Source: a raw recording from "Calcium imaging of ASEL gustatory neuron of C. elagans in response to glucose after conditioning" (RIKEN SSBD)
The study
Adult C. elegans expressing the FRET calcium indicator YC2.60 in the taste neuron ASEL are fed overnight on NaCl-free plates with 100 mM glucose (conditioned) or none (naive), then imaged in a microfluidic device while glucose at the nose is stepped. Groups are naive wild type (control), conditioned wild type and conditioned unc-13(e51), a mutant defective in synaptic transmission.

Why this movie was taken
It is one recording of several, made to compare ASEL responses across these groups. This worm is glucose-conditioned unc-13(e51). Three panels show the same head field: CFP (left), YFP (middle; shared grey scale), YFP/CFP ratio (right; blue 1.5 or less to red 3.5 or more, higher meaning more calcium; brightness follows total fluorescence). There are 241 frames, about 0.54 s apart, over about 130 s; 0.4 µm per pixel. Glucose starts at 15 mM, drops to 0 mM at about frame 101 (54 s) and returns to 15 mM at about frame 201 (109 s); switch frames are inferred from the protocol. Images are background-subtracted and smoothed, without motion, bleaching or bleed-through correction. Movement and focus alter brightness; colour at dim edges or in autofluorescent tissue is not a calcium readout.

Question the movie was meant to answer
Does the ASEL YFP/CFP ratio change around either glucose step in this conditioned mutant, and if so when and in which direction?

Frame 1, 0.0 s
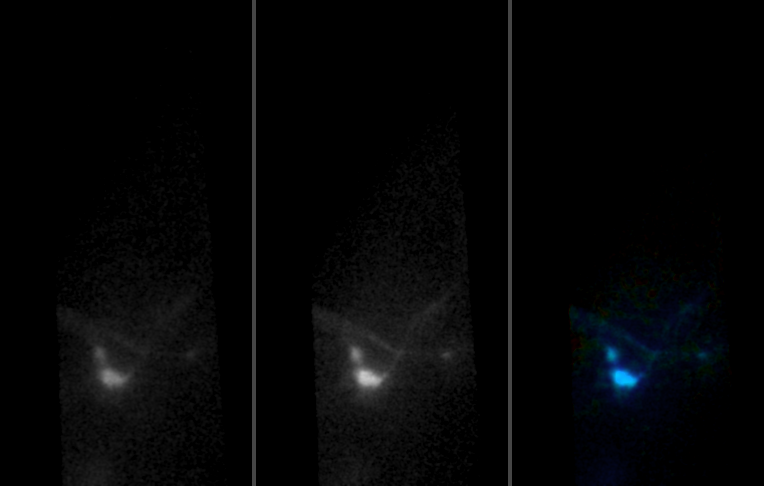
The system is ASEL, the left ASE taste neuron in the worm's head. Its dendrite runs to a sensory cilium at the nose and its axon enters the nerve ring, where it synapses onto interneurons. In other work, rising NaCl excites ASEL through cGMP signalling and TAX-2/TAX-4 channels, and the depolarization admits calcium. Calcium binding to YC2.60 increases energy transfer from CFP to YFP, so YFP/CFP rises.

This animal was fed overnight with glucose and no NaCl, and the experiment asks whether that history lets ASEL respond when glucose is removed and returned. UNC-13 primes synaptic vesicles for release, so *unc-13(e51)* severely reduces chemical transmission. A surviving response would favour sensing within ASEL itself, although gap junctions and residual peptide release could still contribute.

ASEL is now in 15 mM glucose, and its calcium appears low to moderate. The brightest body, probably the soma, emits well in both channels with a fairly even ratio of roughly 2, toward the low end of the scale. A thin process rises from it to meet fainter strands, probably neurites, but their identity is uncertain, as is that of the smaller bright patch beside the soma. One frame gives a starting level, not proof of a stable baseline.

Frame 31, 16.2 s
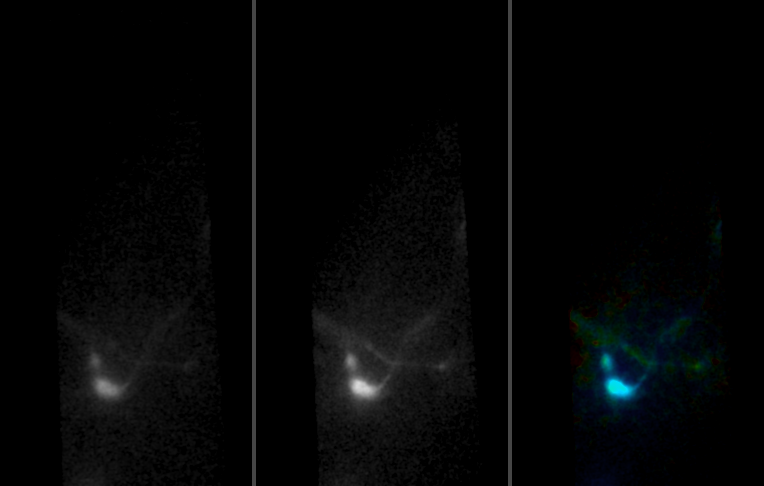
ASEL's calcium fluctuates even though glucose is still inferred to be steady at 15 mM, so this change is probably spontaneous rather than a response to the step. The soma's YFP/CFP ratio drifts slightly down over the first 5 to 8 s. It then climbs between about 11 and 13.5 s, and by 16 s has eased a little but remains above its starting level.

The smaller patch and the neurite-like strands rise along with the soma, and at the peak CFP dims relative to YFP. That pattern suits greater energy transfer within YC2.60 better than a focus shift, which should change both channels together, although slight head movement adds uncertainty. The strands reach a higher ratio, possibly because calcium builds up quickly in thin processes, but their dim signal makes that comparison weak.

With UNC-13-dependent release impaired, the rise may come from ASEL's own channels, though gap junctions or peptides could contribute. Either way, the baseline is not flat, and any response at 54 s must stand out from swings like this.

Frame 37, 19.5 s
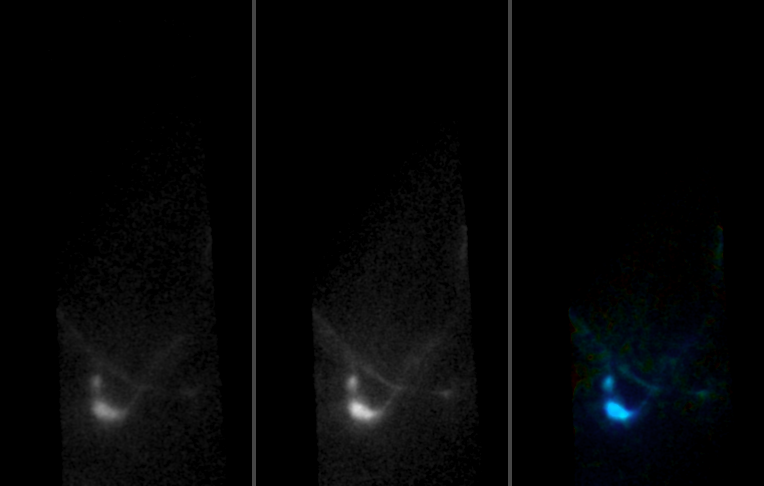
ASEL's calcium is now falling, but only part of the way back, so the rise that peaked near 13.5 s combines a brief peak with a level that has not yet reset. The soma's YFP/CFP ratio slips from 2.0 at 16.2 s to about 1.93 at 19.5 s. That is near the value at 0 s, but well above the trough of about 1.73 from which the rise began. The smaller patch and the neurite-like strands fall with it. Thin processes may clear calcium sooner because they have more membrane per volume, but their signal is too dim to establish a lead.

The head shifts during the fall, but CFP has recovered by about 10% since the peak while YFP has barely changed, as expected if YC2.60 is releasing calcium. Reduced calcium entry while pumps and exchangers remove calcium probably explains it. YC2.60 binds calcium very tightly, with a dissociation constant near 0.04 µM, and its relative YC3.60 takes about 3 s to let go (PMC4243560), so the true fall could be quicker than the ratio suggests.

Glucose is still inferred to be 15 mM, so ASEL can shift its calcium within several seconds without a step. A single small rise or fall near 54 s would therefore be weak evidence of a glucose response.

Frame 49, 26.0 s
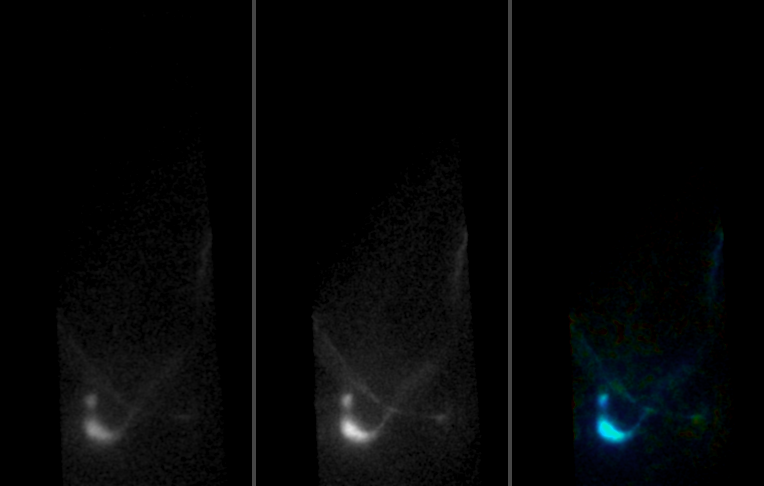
ASEL's calcium is rising again with glucose still inferred to be at 15 mM, so the earlier transient was not a one-off. The soma's YFP/CFP ratio stays low until about 20.6 s, then climbs gradually to 26.0 s, the highest point of this interval. CFP from the soma dims while YFP holds up, as expected if more YC2.60 is binding calcium; the head moves by 26.0 s, but the climb is already under way.

The smaller patch rises less clearly than the soma. The process leaving the soma also shifts upward, and the faint spot beyond it reads higher from about 21.7 s, but that spot is too dim to show that calcium rises there first.

Repeated slow swings could come from ASEL's own membrane or channel activity, with UNC-13-dependent input impaired, though gap junctions, peptides or small flow changes at the nose remain possible. If this rise continues toward 54 s, it could be mistaken for a step response.

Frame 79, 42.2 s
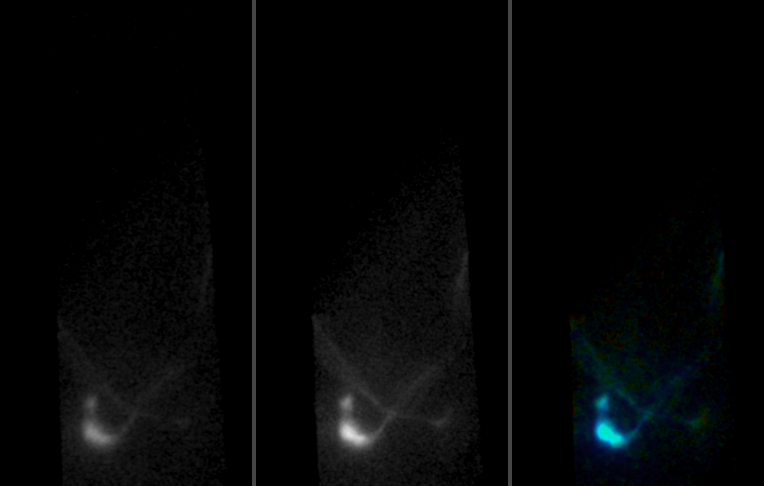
ASEL's calcium fluctuates only slightly with glucose still inferred at 15 mM, and the rise at 26.0 s did not build toward the step. The soma's YFP/CFP ratio stays between about 2.0 and 2.1: a little lower at 28.7 and 31.4 s, higher from 34.1 to 36.8 s, back to 2.0 by 39.5 s and up again to about 2.1 at 42.2 s. The smaller patch and neurite-like strands broadly follow.

ASEL therefore holds calcium somewhat above its low point before 11 s, with calcium entry nearly matched by pumps and exchangers. The small swings are probably driven by ASEL's own channels, although gap junctions and peptides remain possible. Each is only a few times the frame-to-frame flicker, and their spacing is too uneven to call a rhythm.

The drop after 36.8 s comes from YFP dimming while CFP barely changes, so slight movement or focus may contribute to it. The haze around ASEL gives no independent check because it partly contains light scattered from the neuron itself. A convincing response at 54 s should outlast or exceed these swings.

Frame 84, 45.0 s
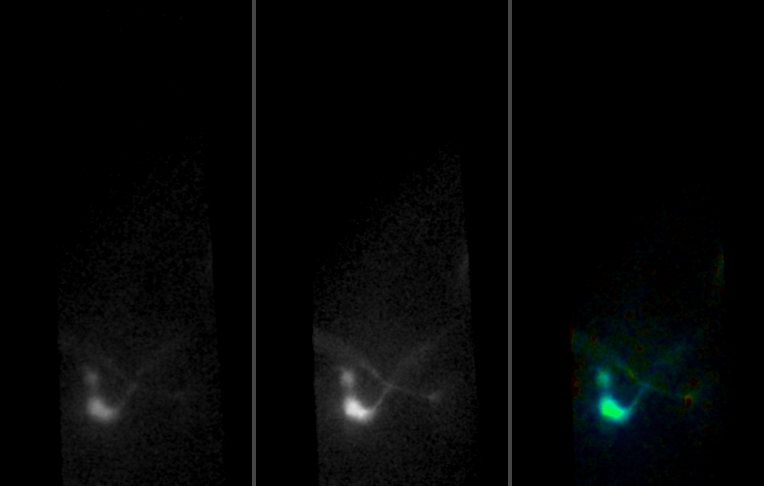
ASEL's calcium climbs again, still about 9 s before the inferred glucose step, so this rise probably reflects ongoing activity rather than glucose removal. The soma's YFP/CFP ratio increases in every frame, from about 2.1 at 42.2 s to 2.3 at 44.4 to 45.0 s, its highest value so far. The smaller patch changes less and turns upward mainly by 45.0 s.

The head slides steadily during the climb, so a change in focus may contribute. CFP falls by about 4% while YFP rises by about 7%, however, and opposite changes in the two channels favour a real rise, with more YC2.60 binding calcium.

The process leaving the soma stays below it, weakening my earlier idea that thin processes build up calcium faster; the scattered high values along the dim strands are unreliable. Net calcium entry, perhaps through voltage-gated channels, probably outpaces removal here. If the elevation persists, ASEL will meet the step from a raised baseline, making a simple decay easy to mistake for a response.

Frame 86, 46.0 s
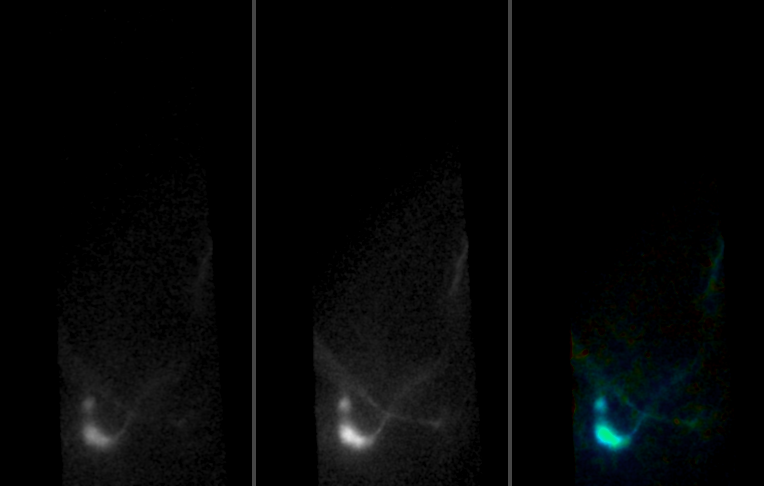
ASEL's calcium probably turns down again instead of holding its peak, about 8 s before the inferred glucose step. The soma's YFP/CFP ratio slips from roughly 2.3 at 45.0 s to just under 2.2 at 46.0 s, with the drop already visible at 45.5 s. The smaller patch falls slightly too, and the process leaving the soma stays low. Reduced calcium entry, with pumps and exchangers still removing calcium, would explain this, and YC2.60's slow calcium release could make the true fall steeper.

The head moves quickly during this second, however, and a strand along its far edge brightens in both channels, so the focal plane has probably shifted. A drop this small could therefore be partly optical. The high reading at the faint spot beyond the process also fades, which supports treating such dim values as unreliable.

If the decline is real, the raised baseline I warned about may not last until the step, but a fall beginning here cannot be attributed to glucose removal.

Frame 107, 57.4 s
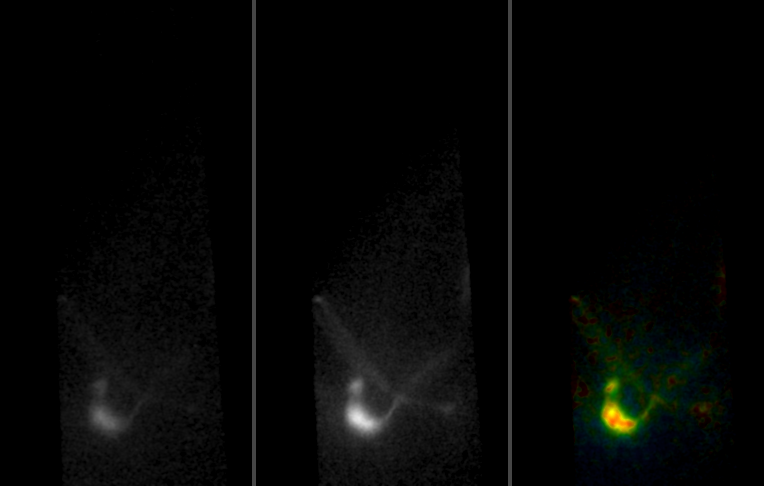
ASEL's calcium rises sharply at the inferred removal of glucose, the first change here to clearly exceed its spontaneous swings. Beforehand the soma's YFP/CFP ratio dips to about 2.05 near 49 s, then swells to about 2.45 at 51.5 s, the largest swing so far, and is falling back through 2.15 at 54.2 s. It then reverses to 2.35 at 54.7 s, 2.7 at 55.2 s and nearly 3.2 at 57.4 s. CFP drops by about 20% while YFP rises by about 12%, as expected when YC2.60 binds calcium.

The smaller patch and the process leaving the soma rise too. The far-edge strand also climbs within the same second before it fades from focus, which suits it being ASEL's dendrite. The haze just below the soma rises less, probably from scattered ASEL light, while the head tissue nearer the nose keeps its ratio, so optics alone are unlikely to explain this.

The five companion recordings I compared, two of them from naive wild-type worms, rise within the same half second, so coincidence is unlikely. Glucose removal probably depolarizes ASEL and opens voltage-gated calcium channels; the L-type channel EGL-19 does this when NaCl rises in other work (PMC6401061). Such a response in *unc-13* favours sensing within ASEL, though gap junctions, peptides or a flow change at the switch remain possible.

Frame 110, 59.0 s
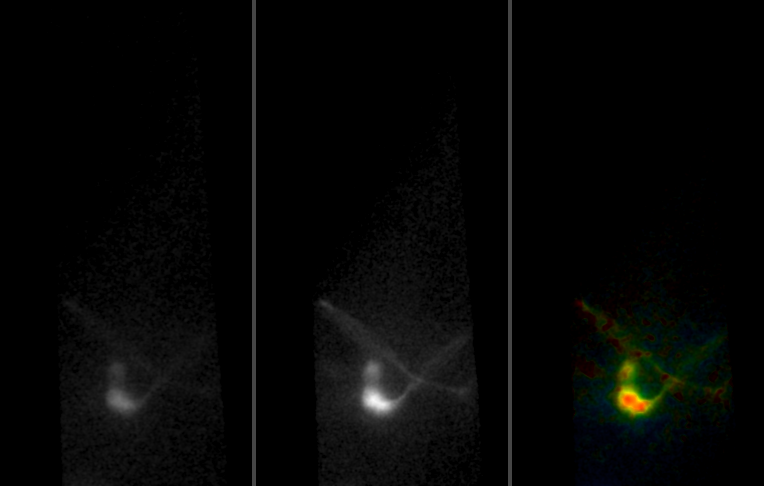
ASEL holds its calcium high about 5 s after the inferred glucose removal, so the sharp rise has slowed into a raised level that may still be creeping up. The soma's YFP/CFP ratio is about 3.15 from 57.4 to 58.5 s and nearly 3.3 at 59.0 s, a difference only a few times the frame-to-frame flicker. The smaller patch stays raised too.

The head keeps shifting and both channels brighten, so ASEL is probably moving into better focus. The soma's ratio barely responds to that brightening, which strengthens the case against a purely optical rise. The strands' patchy high values remain too dim to trust.

Continued calcium entry probably now roughly balances removal by pumps and exchangers. YC2.60's tight binding could also flatten the reading if it nears saturation, and its slow release could prolong it. The size now favours a glucose-off response over a spontaneous swing, but this duration is not yet clearly longer than the earlier transients.

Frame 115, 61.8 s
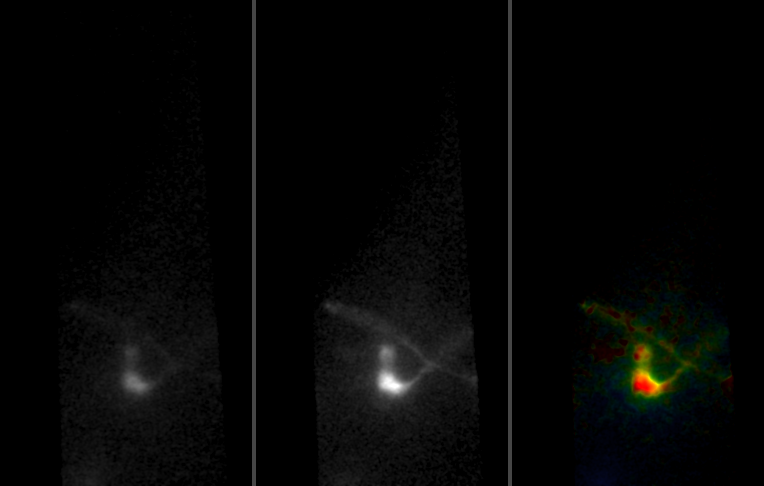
ASEL's calcium creeps up a little further about 8 s after the inferred glucose removal, completing the slowing rise rather than starting a new one. The soma's YFP/CFP ratio is about 3.26 at 59.6 to 60.1 s and 3.33 from 60.7 to 61.8 s. The smaller patch follows at about 3.1 to 3.2. The process leaving the soma stays somewhat lower.

The head drifts and both channels brighten as ASEL comes into better focus, which should largely cancel in the ratio. Autofluorescent tissue deeper in the head, back in view here, keeps nearly the same low ratio it had before the step, so a general shift in channel balance does not explain the elevation.

Calcium entry, perhaps through voltage-gated channels, probably still slightly exceeds removal as the two approach balance. The extra rise argues that YC2.60 was not fully saturated at 59.0 s, although the scale's top is now close. The total change is larger and longer than the earlier spontaneous ones, strengthening the case for a glucose-off response despite impaired UNC-13-dependent release. Gap junctions or peptides remain possible contributors.

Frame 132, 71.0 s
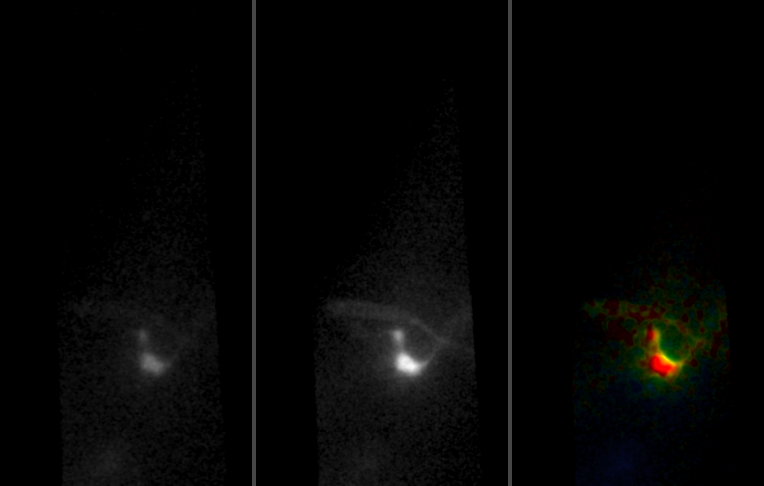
ASEL keeps its calcium high from about 8 to 17 s after the inferred glucose removal, so the rise has become a sustained elevation. The soma's YFP/CFP ratio stays at roughly 3.3 to 3.5, with small dips and recoveries that barely exceed flicker. It is among its highest values at 66.1 and 71.0 s. The smaller patch strengthens and stays high. The head shifts by 71.0 s without lowering the soma's ratio, and autofluorescent tissue deeper in the head keeps a ratio below 1, close to its value before the step.

This elevation now outlasts as well as exceeds the earlier spontaneous swings, meeting the test I set before the step. ASEL probably remains depolarized while glucose is absent, with continued calcium entry roughly matching removal. YC2.60's slow release alone is unlikely to hold it up this long. Saturation could hide further changes, although ASEL reaches ratios of about 4 to 6 in some companion recordings, which argues that the indicator is not at its ceiling here. Persistence despite impaired UNC-13-dependent release favours sensing within ASEL, although gap junctions and peptides remain possible. Glucose return will test whether the elevation depends on its absence.

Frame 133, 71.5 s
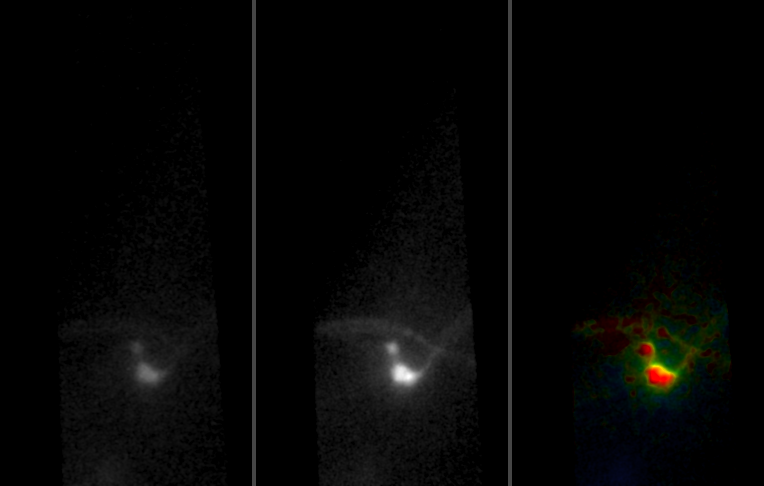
ASEL still holds its calcium high about 17 s after the inferred glucose removal, with no clear change over this half second. The soma's YFP/CFP ratio stays near 3.4, and the smaller patch also remains high. Calcium entry probably still roughly balances removal by pumps and exchangers.

The head jumps by somewhat less than a soma's width, yet the soma's ratio holds, which again argues that position alone does not produce the elevation. The smaller patch looks rounder and more evenly high now, but it is small and its CFP is dim, so this is not evidence of a local calcium rise. *unc-13* animals move poorly, so the jump could come from residual muscle activity or from flow in the device; the frames cannot separate these.

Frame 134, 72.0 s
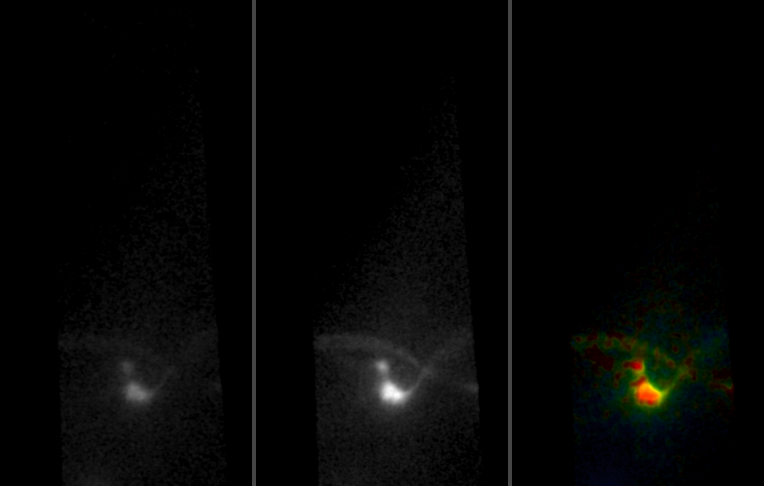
ASEL still holds its calcium high about 18 s after the inferred glucose removal, although the soma's YFP/CFP ratio slips from roughly 3.4 to 3.3 in this single frame. A small real fall is possible if calcium entry briefly weakens while pumps and exchangers keep working, but the head has just jumped again, by about a soma's length or 9 µm, so a change in focus or scattered background is as likely.

The ratio looks uneven, with the soma and smaller patch reading higher along one flank and lower toward the side where the process leaves. The soma has shown a similar unevenness since the elevation began, and it is no stronger now, so this movement did not create it. CFP and YFP are recorded at the same instant, so motion between them cannot explain it either. Dim CFP and background at the cell's edges are more likely causes than a calcium gradient within the cell.

Motion may shift the ratio by about a tenth, far short of the rise since 54 s. Only a decline that continues once the head settles would suggest that the elevation is ending before glucose returns.

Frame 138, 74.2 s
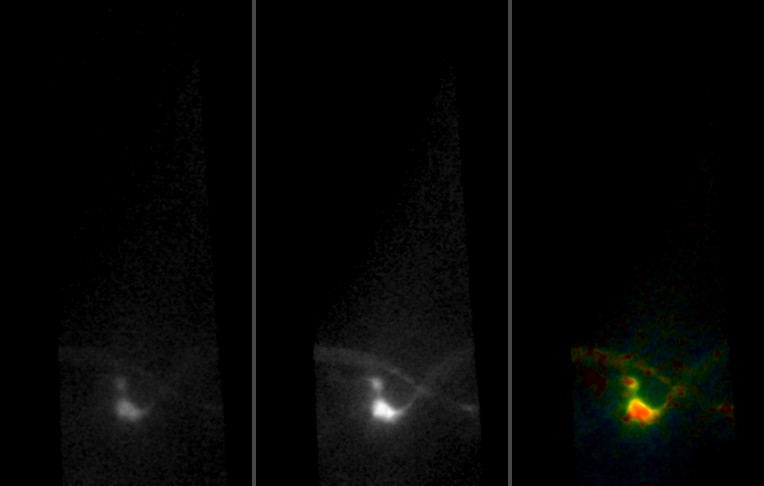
ASEL still holds its calcium high and steady about 20 s after the inferred glucose removal, marginally below its earlier peak. The soma's YFP/CFP ratio stays at about 3.3 from 72.0 to 74.2 s, with differences within flicker. It neither recovers the tenth lost when the head jumped nor falls further. The smaller patch stays high but is more sensitive to noise because of its small size.

The head slows from 73.1 s without a further change in the ratio, so the drop at 72.0 s did not begin a steady collapse. Its timing points to the new position or focus of the cell as the likeliest reason for the small offset. A slight real decline, with calcium entry falling a little behind pumps and exchangers, remains possible. The ratio is still far above its pre-step level of about 2.1, so the glucose-off elevation persists.

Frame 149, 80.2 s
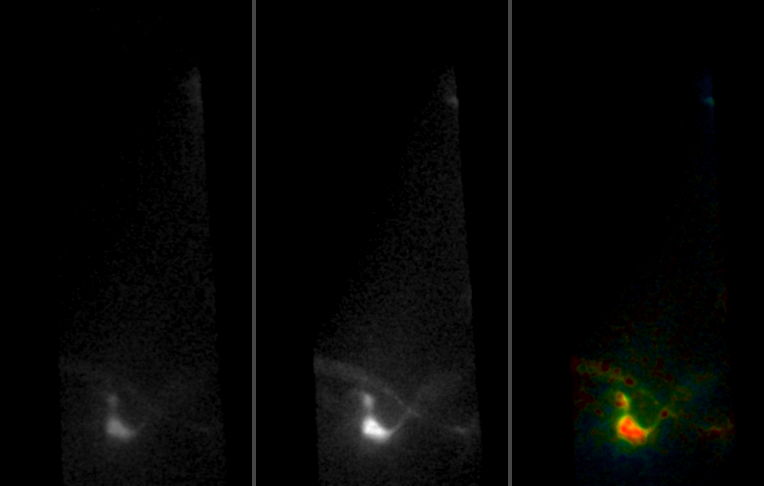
ASEL still holds its calcium high about 26 s after the inferred glucose removal, and the slow decline I left open at 74.2 s does not develop. The soma's YFP/CFP ratio stays near 3.3, easing slightly around 77 to 78 s and reaching about 3.35 at 80.2 s. It averages only about a tenth below its level before the head jump at 72.0 s. The smaller patch fluctuates more but shows no lasting trend. Continued calcium entry probably still balances removal, so any channel inactivation or sensory adaptation must be weak so far.

A faint signal near the nose becomes visible from about 78 s, with a small spot clearer in YFP at 80.2 s. It could be ASEL's dendritic ending coming into view, but tissue autofluorescence is also possible. Its low ratio, at a dim edge during head movement, does not show that calcium is lower at the sensory ending than in the soma.

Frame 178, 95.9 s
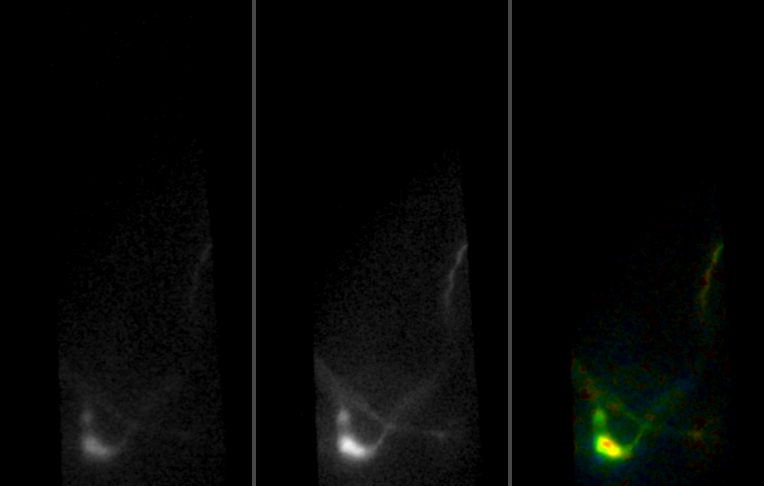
ASEL's calcium steps down while glucose is still inferred to be absent, beginning about 20 s before its return, so the glucose-off elevation is partly subsiding on its own. The soma's YFP/CFP ratio holds near 3.3 through 88.3 s, falls to about 3.1 by 90.5 s and 3.0 by 92 s, then stays level to 95.9 s. The smaller patch falls with it to about 3.0. Both remain well above the soma's pre-step level of about 2.1.

Channel inactivation or sensory adaptation may now let removal outpace calcium entry. A downward spontaneous swing on top of the elevation is equally possible. Photobleaching should be more gradual.

The far-edge strand, probably ASEL's dendrite, returns to view during the fall, so the focal plane is changing. YFP also dims by about 7% while CFP hardly changes, where calcium release alone should brighten CFP, so focus may contribute. The larger head shift comes only after the ratio has settled. A further fall after glucose returns must now be separated from this earlier step.

